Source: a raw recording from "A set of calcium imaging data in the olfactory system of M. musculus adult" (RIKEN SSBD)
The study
The authors use in vivo two-photon GCaMP imaging in adult mice to compare activity during nasal airflow and during odors at several dilutions, in sensory neuron cell bodies, their axon terminals in olfactory bulb glomeruli, and mitral/tufted cells.

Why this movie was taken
It is one trial of a concentration series in one mouse that includes octylamine, 'Pna' (probably phenethylamine) and no-odor blanks. The label reads octylamine 1:2700 (name and dilution inferred). The mouse is tracheotomized, with artificial sniffing at one cycle per 0.6 s (inferred). Mitral/tufted cells of the olfactory bulb, probably their dendrites in glomeruli (inferred), express the calcium sensor GCaMP3. Both panels show the same 509 x 24 µm strip. Top: fluorescence (gray). Bottom: dF/F against the mean of 37-42 s, blurred by 4 µm: black no change, red +30%, yellow +80%, white +150% or more, blue -25%, cyan -50%. Each frame averages 3 scans, 0.106 s apart; the excerpt covers 37.0-76.9 s of a 77 s recording. Stimulus times are unknown and there is no breathing trace. Motion and bleaching are not corrected; the detector offset is not subtracted.

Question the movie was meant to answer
Does mitral/tufted cell calcium change during a trial with this octylamine dilution, and if so where in the strip, when, and in which direction?

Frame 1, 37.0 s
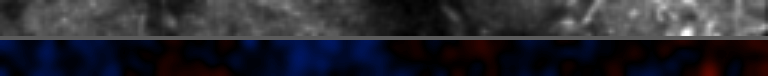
Mitral and tufted cells are the output neurons of the olfactory bulb. Each typically sends one apical dendrite into a single glomerulus, where the axons of sensory neurons sharing one odorant receptor release glutamate onto its tuft. Periglomerular and short-axon cells can inhibit both the axon terminals and the tufts, and granule cells inhibit the lateral dendrites, so an odor can raise the output of one glomerulus and lower that of another. GCaMP3 reports the calcium that enters during spiking and dendritic depolarization; a fall in signal is visible only if the cells were already active. Octylamine, a volatile amine, should engage only glomeruli whose receptors bind it at this dilution, while pumped airflow alone may drive some sensory neurons rhythmically.

For now the cells appear to be at rest or idling with the airflow. Mottled neuropil, probably dendritic tufts of neighbouring glomeruli, is interrupted by a dim gap with little labelled process, perhaps a vessel or a glomerular border, and the brightest processes lie at one end of the strip. Calcium departs only weakly from the baseline mean, slightly below it in some neuropil and slightly above in other patches. This frame belongs to the baseline window, so these differences probably reflect noise, slight motion or sniff phase; one frame cannot separate them.

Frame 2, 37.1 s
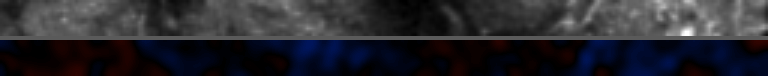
The mitral/tufted cells show no clear response over this tenth of a second, though calcium is moving in different directions in different places. Neuropil at the end away from the brightest processes goes from about 3% below its baseline mean to slightly above it, while tissue around the brightest processes slips from slightly above to a few percent below. The tissue is displaced by no more than about 0.1 µm between the two frames, so sideways brain movement is a poor explanation. Small calcium differences at different phases of an airflow-driven cycle would fit, and so would noise or a slight change in depth. GCaMP3 does not rule out real calcium clearance: its decay took roughly 0.2 s in beating heart cells (PMC4630588), so it can lose a few percent in a tenth of a second.

The neuropil beside the dim gap stays weakly below its mean in both frames. That could be a low phase of airflow-driven activity, but two frames cover only about a sixth of an artificial sniff cycle, too little to show a rhythm. An odor response should instead build and persist within particular glomeruli.

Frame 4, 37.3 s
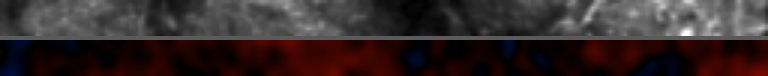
The tufts may now be entering the active phase of an airflow-driven cycle, though the rise is still within baseline-sized fluctuations. The neuropil beside the dim gap, weakly below its mean in the first two frames, moves above it by 37.2 s and stays there at 37.3 s. Tissue around the brightest processes follows about a tenth of a second later, while the dim gap changes little. Pumped air may stimulate sensory neurons mechanically, and their glutamate would depolarize the tufts. Glomeruli can follow at different phases of a sniff, which could explain the lag.

A rise this quick is plausible for GCaMP3, and it slightly strengthens the earlier idea of a low sniff phase. Yet a small shift in focal depth could brighten much of the neuropil too. Recurrence every 0.6 s would favour airflow; nothing here yet points to octylamine, since the change is weak and widespread rather than strong in particular glomeruli.

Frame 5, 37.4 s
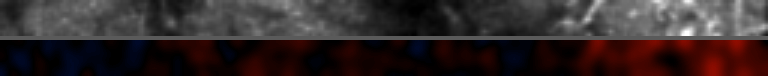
Calcium keeps rising in the processes at the bright end of the strip, while the neuropil beside the dim gap is already falling back toward its mean. The bright end has climbed over two successive frames to roughly 10% above baseline, and the gain covers most of that tissue rather than one process. This could be a glomerulus, or part of one, whose tufts receive airflow-driven input later in the sniff cycle than their neighbours. The processes keep the same outlines and hardly move as they brighten, so a sideways shift is a poor explanation, though a slight change in focal depth remains possible.

The gap-side neuropil loses most of its small rise within about a tenth of a second. A drop of a few percent is within reach of GCaMP3, so it fits the falling side of a brief airflow-driven pulse. Tufts in these two places would then be active in sequence. Only a repeat about 0.6 s later would tie this to airflow, and nothing yet identifies octylamine as the cause.

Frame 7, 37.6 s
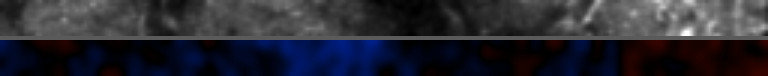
The tufts are passing from the higher to the lower phase of a slow oscillation. The neuropil beside the dim gap drops below its mean at 37.5 s and further at 37.6 s, to about 8% down, while the processes at the bright end lose most of their rise but stay slightly above their mean. The gap-side neuropil was also low at 37.0-37.1 s, so its low phase returns after about one artificial sniff. That supports airflow as the driver: sensory input would fall between pulses and calcium would be cleared, with the bright end lagging.

Neuropil at the other end dips at 37.5 s and is recovering by 37.6 s, just as it did between the first two frames, so it may run slightly ahead of the gap-side tufts rather than flickering with noise. The tissue shifts by less than about 0.15 µm throughout, which argues against sideways movement, though a small change in depth is harder to exclude. One repeat is not yet a rhythm. Lateral inhibition is possible but not needed, and nothing here points to octylamine.

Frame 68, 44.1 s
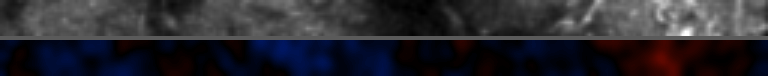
The tufts now show a steady airflow-like rhythm. About ten cycles have passed since 37.6 s, each close to 0.6 s, with the neuropil beside the dim gap swinging about 8% either way. The far end leads it by about 0.1 s and the bright end follows by about 0.15 s, in a fixed order, while tissue just across the gap hardly oscillates. Sideways movement locked to the pump is no more than about 0.1 µm, so movement is an unlikely source, although changes in depth are harder to measure. In anesthetized and head-fixed rodents, airflow drives the sensory axons of about half the glomeruli (PMC13116878), which would explain why some territories here follow the sniff and others do not.

From about 41.6 s a small patch among the brightest processes also gains signal. The patch, about 10-20 µm across, stays roughly 10-20% above its mean from 43.5 to 44.1 s, even when its surroundings dip below theirs, and the bright end as a whole has sagged by about 5%. Spontaneous firing in one tufted-cell process could cause the spot, but so could a small local change in depth. No whole glomerulus shows a sustained response.

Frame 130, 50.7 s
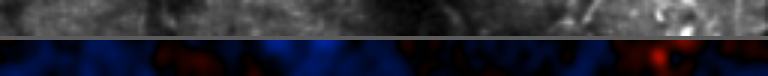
The airflow rhythm continues while its average level sinks slowly, and one small spot among the brightest processes still holds raised GCaMP3 signal. The spot, roughly 10-15 µm across, stays about 10-25% above its baseline mean from 50.1 to 50.7 s, even while surrounding processes fall below theirs. It lies on a curved bright process. The tissue has drifted along the strip by only about 0.1-0.2 µm, so a sideways slide of that process is unlikely. Sustained activity in one tufted-cell process or a small local change in depth remain open, and the spot alone does not choose between them.

The neuropil beside the gap is deepest at 50.2-50.3 s, near its mean by 50.5 s and low again at 50.7 s; the bright end bottoms out about 0.1 s later, then recovers. The repeated order fits airflow-locked input reaching different tufts at different phases. The average in the gap-side neuropil is now about 6% below baseline, and the no-odor blank trial sinks by the same amount over the same period. Bleaching or slow adaptation to the airflow therefore explains it better than octylamine; no glomerulus yet shows odor excitation or inhibition.

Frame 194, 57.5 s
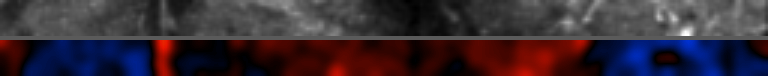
Several groups of tufts have just switched on together, the first odor-like response of this trial. At about 55.7 s the neuropil beside the dim gap jumps within 0.2 s from below baseline to nearly +20%, with its sniff rhythm riding on top. Tissue across the gap, which had no rhythm, climbs to about +13% over the next 0.7 s, and a thin process crossing the narrow dim band lights up by about 20-25%. At the same moment the far end falls to 6-8% below baseline and its sniff rhythm collapses to about a quarter of its earlier size, as inhibition or a change in its sensory input would produce.

A focal shift is a poor explanation. The tissue moves only about 0.1-0.3 µm, and the outlines of nearby processes persist, so the thin process is more likely a dendrite filling with calcium than one drifting into view. The rise is also absent at this time in the no-odor blank, but present in the octylamine 1:900 trial and in both Pna trials that I compared, so odor delivery is the probable cause. The response is not specific to octylamine, since Pna excites the same territories.

The bright end stays near the slightly lowered level it already had, apart from a brief rise at 56.5 s, so it shows no octylamine suppression. The neuropil beside the gap swings up at 57.0-57.1 s and down by 57.4 s, still following the sniff. The persistent spot has faded.

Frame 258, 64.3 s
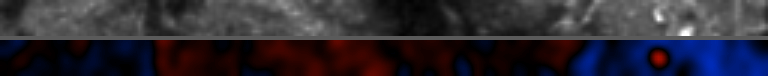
The odor-like response fades and then ends. The neuropil beside the dim gap adapts from about +14% to about +5% while continuing to follow the sniff, and tissue across the gap falls more slowly, staying near +10% until about 62 s. At roughly 62.3 s the state switches off: tissue across the gap is back at baseline within about a second, the process over the narrow dim band fades, and the gap-side neuropil misses most of one sniff beat and undershoots before its rhythm resumes near 63 s. Far-end tufts regain their rhythm at the same time and rise from about 8% to about 3% below baseline, so their loss of drive also belonged to this period of about 6.6 s.

The shared end fits withdrawal of an odor and release of the far end from inhibition, though a change in sensory input to the far end would look similar. The tissue does not slide back as the signals fall, so movement does not explain the reversal. By 64.0-64.3 s the gap-side neuropil again moves through its low and high phases.

Tissue around the bright processes stays about 10% below its mean with a weaker rhythm, much as in the blank, so slow drift, bleaching or adaptation explains it better than octylamine inhibition. The spot there returns as the odor-like state ends; that timing hints at neural activity but does not prove it.

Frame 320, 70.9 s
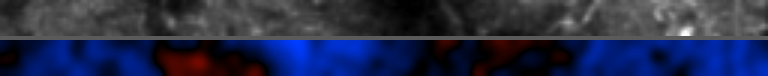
The tufts that followed the sniff have all lost their drive at once. Through the six seconds after 64.3 s the rhythm ran normally, and the neuropil beside the dim gap regained its baseline average. After a last beat at about 70.3 s this neuropil falls without another upstroke, from roughly 10% above baseline to about 17% below by 70.9 s. The far end and the bright end fall with it, each from its own last peak, while the two places with little rhythm, across the gap and beside the narrow dim band, hold their level or sit a few percent above it. The decline is smooth, with a time constant near 0.3 s, as expected if firing stops and calcium is cleared from GCaMP3.

Loss of airflow input is the best explanation. The drop is largest where the rhythm was strongest, and the blank trial shows the same loss in the same tissue with no odor given. The pump probably stops here, although no airflow trace confirms it. It follows that these tufts were not at rest during the baseline: airflow had been holding their calcium up. Inhibition recruited by octylamine is not needed for this fall. A focal change would not be expected to pick out only the rhythmic territories.

The spot among the bright processes also fades to baseline or below.

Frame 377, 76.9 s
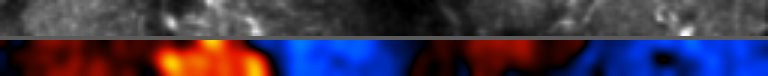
A glomerulus-sized group of mitral/tufted dendrites has become strongly active after the sniff rhythm stopped. The territory, about 70 µm wide between the narrow dim band and the gap-side neuropil, starts to rise at about 71.1 s, reaches most of its height by 73 s, and holds about +35% on average to 76.9 s, with brighter patches near +50-70%. Its processes brighten in place, so a focal shift is a poor explanation.

The neighbouring gap-side neuropil settles about 20-30% below baseline by 71.2 s and stays there with no rhythm. Its fall began before the active territory rose, so that territory cannot have started it. The far end stays about 12% down until 72.8 s, then climbs above baseline, and tissue across the gap rises to about +10%.

The blank trial repeats much of this: the same neuropil stays down, the far end dips and recovers, tissue across the gap rises equally, and the bright end is lowered at least as much. Those changes probably follow the end of airflow. The strong territory is different: in the blank it gains only about 10% over its level before the stop. It reached about +90% after octylamine 1:900, where its rise began near the end of the odor period, and rose after both Pna trials too. A delayed effect of odor, perhaps odorant lingering in the still nose or release from inhibition, is likely but unproven, and it is not specific to octylamine.

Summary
Sensory axons excite mitral/tufted dendrites in olfactory bulb glomeruli, local interneurons inhibit them, and GCaMP3 reports the resulting calcium. From 37 s the tufts in several territories followed a 0.60 s rhythm, the artificial sniff period, in a fixed order; sideways movement was too small (about 0.1 µm) to explain it, and tissue across the dim gap hardly took part. From about 55.7 to 62.3 s an odor-like response appeared: the gap-side neuropil, the tissue across the gap and a thin process over the narrow dim band rose by about 13-25%, then adapted, while the far end sank slightly and nearly lost its rhythm. At about 70.3 s the rhythm stopped everywhere and the tufts that had followed it lost calcium within a second, as they also did in the blank, so the pump probably stopped. A territory about 70 µm wide then rose from 71.1 s to about +35% and stayed high to 76.9 s. Tissue position stayed within about half a micrometre throughout.

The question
Yes, calcium changes in this trial. The most likely octylamine response lies at 55.7-62.3 s: excitation on both sides of the dim gap and in the thin process, and weaker drive at the far end. The blank shows no such excitation at this time and a smaller loss of rhythm at the far end; the octylamine 1:900 trial shows the same pattern. Pna excites the gap-side territories too, so they are not octylamine-specific. The bright end responds strongly to Pna 1:2700 but not to this octylamine dilution, and its slow lowering here resembles the blank. The fall from 70.3 s, by 20-30% in the gap-side neuropil, is not an odor response, because the blank repeats it; so are the late rises across the gap and at the far end. The strong late territory exceeds the blank (about +35% against +6%) and is probably a delayed effect of odor. Stimulus and pump times were not recorded, and each condition was compared in a single trial, the blank at a slightly different position, so these causes are inferred.

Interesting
1. Airflow alone holds calcium up in some glomeruli. When the rhythm ends, only the rhythmic territories fall, with a time constant near 0.3 s. I am confident of the loss and fairly sure it is the end of airflow. Others report airflow responses in the sensory axons of about half the glomeruli (PMC13116878). A pump trace, and stopping the pump at other times, would test it.

2. During the odor period the far end's rhythm shrinks to about a quarter while its neighbours are excited, and both changes end together. Inhibition from active glomeruli could cut its airflow drive, but odor might also act on its sensory neurons. I am moderately sure of the change (it repeats with octylamine 1:900) and unsure of its cause. Imaging the axon terminals there, then blocking GABA receptors locally, would separate the two.

3. The late territory hardly responds during the odor itself, yet rises after airflow stops, and after octylamine 1:900 it begins to rise near the end of the odor period. Odorant lingering in the nose, or release from inhibition, could explain this. The delay is clear; the mechanism is a guess. Prolonging or flushing the airflow after the odor would test it.

